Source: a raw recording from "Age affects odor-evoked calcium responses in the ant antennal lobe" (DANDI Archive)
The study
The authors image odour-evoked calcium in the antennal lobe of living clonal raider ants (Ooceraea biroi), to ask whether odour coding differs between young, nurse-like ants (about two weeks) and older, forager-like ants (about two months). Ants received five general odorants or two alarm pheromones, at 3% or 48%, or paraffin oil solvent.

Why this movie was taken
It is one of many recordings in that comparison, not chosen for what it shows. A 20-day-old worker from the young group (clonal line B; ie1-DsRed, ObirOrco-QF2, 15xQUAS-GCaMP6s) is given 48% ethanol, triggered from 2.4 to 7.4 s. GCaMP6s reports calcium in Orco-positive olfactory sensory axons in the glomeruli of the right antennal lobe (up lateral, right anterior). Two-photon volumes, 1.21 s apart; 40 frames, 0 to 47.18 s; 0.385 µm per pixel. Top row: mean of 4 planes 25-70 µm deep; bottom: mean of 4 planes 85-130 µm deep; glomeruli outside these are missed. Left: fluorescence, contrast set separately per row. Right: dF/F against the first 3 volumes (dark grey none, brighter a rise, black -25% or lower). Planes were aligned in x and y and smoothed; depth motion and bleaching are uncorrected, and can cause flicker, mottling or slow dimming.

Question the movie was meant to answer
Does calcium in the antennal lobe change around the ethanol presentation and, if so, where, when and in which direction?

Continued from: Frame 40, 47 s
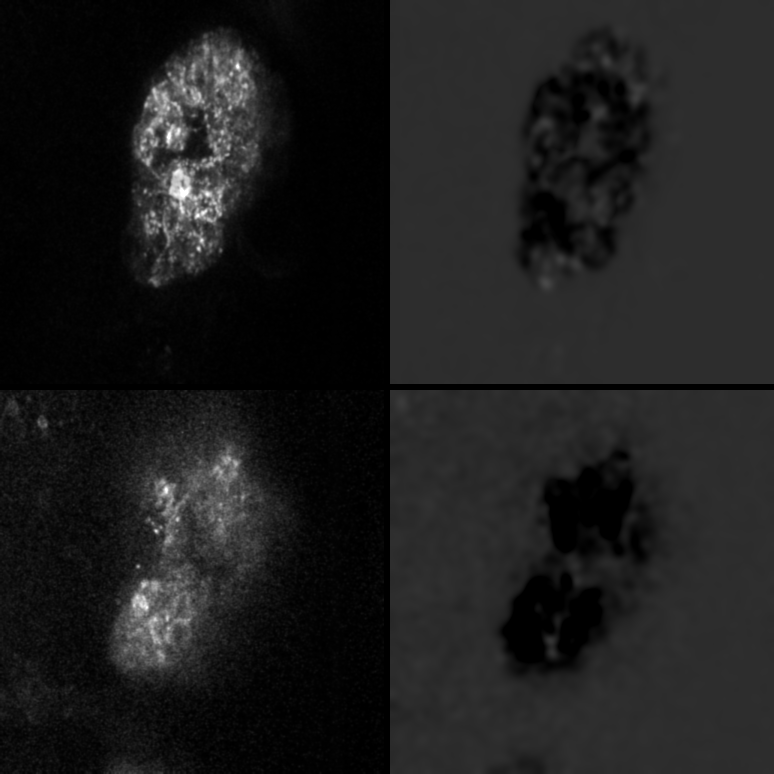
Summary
Odorant-receptor neurons in the ant's antenna send axons to antennal lobe glomeruli, where firing opens presynaptic calcium channels and GCaMP6s brightens. Their unlabelled partners, projection neurons and local interneurons, could be seen only through effects on these terminals. At 0 s the lobe was at rest. Ethanol was triggered from 2.4 to 7.4 s. Terminals in the shallow lateral lobe began to gain calcium by 5 s, peaked about 42% above rest near 7 s, were still about 33% up at 11 s, and crossed their starting level near 20 s, as expected if receptor neurons fired and then quietened. Smaller groups at the posterior, anterior and medial edges rose and fell with them. The rest of the lobe slowly dimmed from the first volumes, before odour, and the deep groups dimmed most; they never recovered, which fits bleaching and depth drift better than inhibition. At 38 s the shallow lobe lurched about 8 µm medially, probably because the ant moved, and was largely back by 41 s. By 47 s the lateral terminals had dimmed like the rest of the shallow lobe, while the deep losses had levelled off at about a quarter of the starting signal.

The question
Yes for a rise, no for a fall. Calcium increased in shallow lateral sensory terminals, first visible at 5 s, strong from 6 to 8 s, still present at 11 s and only a remnant at 16 s. Posterior, anterior and medial edge groups rose too, as did the deep level just beneath the lateral glomeruli, where spread light may contribute. The lobe did not shift sideways during this time. A second 48% ethanol recording from the same ant gave nearly the same shallow map (spatial correlation about 0.8 at 6–8 s), whereas 3-hexanone did not (about 0.1) and raised the lateral region by at most 12%, so chance movement or air flow alone is an unlikely cause. The edge groups are less specific, since 3-hexanone raised them as well. No decrease can be assigned to ethanol: the shallow dimming at 4 s began before the odour and appears in the other recordings, and the deep losses of 6–14% at 5–8 s were absent in the repeat, where the deep groups rose slightly. A solvent trial was not compared, and two recordings of one ant do not establish what young ants do in general.

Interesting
1. The lateral rise outlasted the trigger by several seconds, with about 18% still left at 13 s. It did so in the repeat too, though that one fell faster. Lingering vapour, prolonged receptor firing or slow calcium clearance could explain it; confident of the duration, unsure of the cause. Measure odour at the antenna with a photoionization detector while recording sensilla electrically, and vary pulse length.

2. The deep posterior-medial cluster did not brighten as a whole to ethanol, although 3-hexanone more than tripled its signal in the same ant. Its receptor types are probably poorly tuned to ethanol; moderately sure, because depth drift in this recording could hide a small rise, and the ethanol repeat showed about 12%. Repeat with a calcium-insensitive reference in the same axons and a concentration series.

3. At 38 s the shallow lobe slid medially while the deep posterior-medial cluster barely moved sideways. The brain probably tilted or shifted in depth, perhaps under muscle contraction; confident of the movement, but separate alignment of the planes may have created part of the difference between depths, and neither its cause nor any link to ethanol is known. Film the antennae and mouthparts during imaging and compare jerk timing across odour and solvent trials.

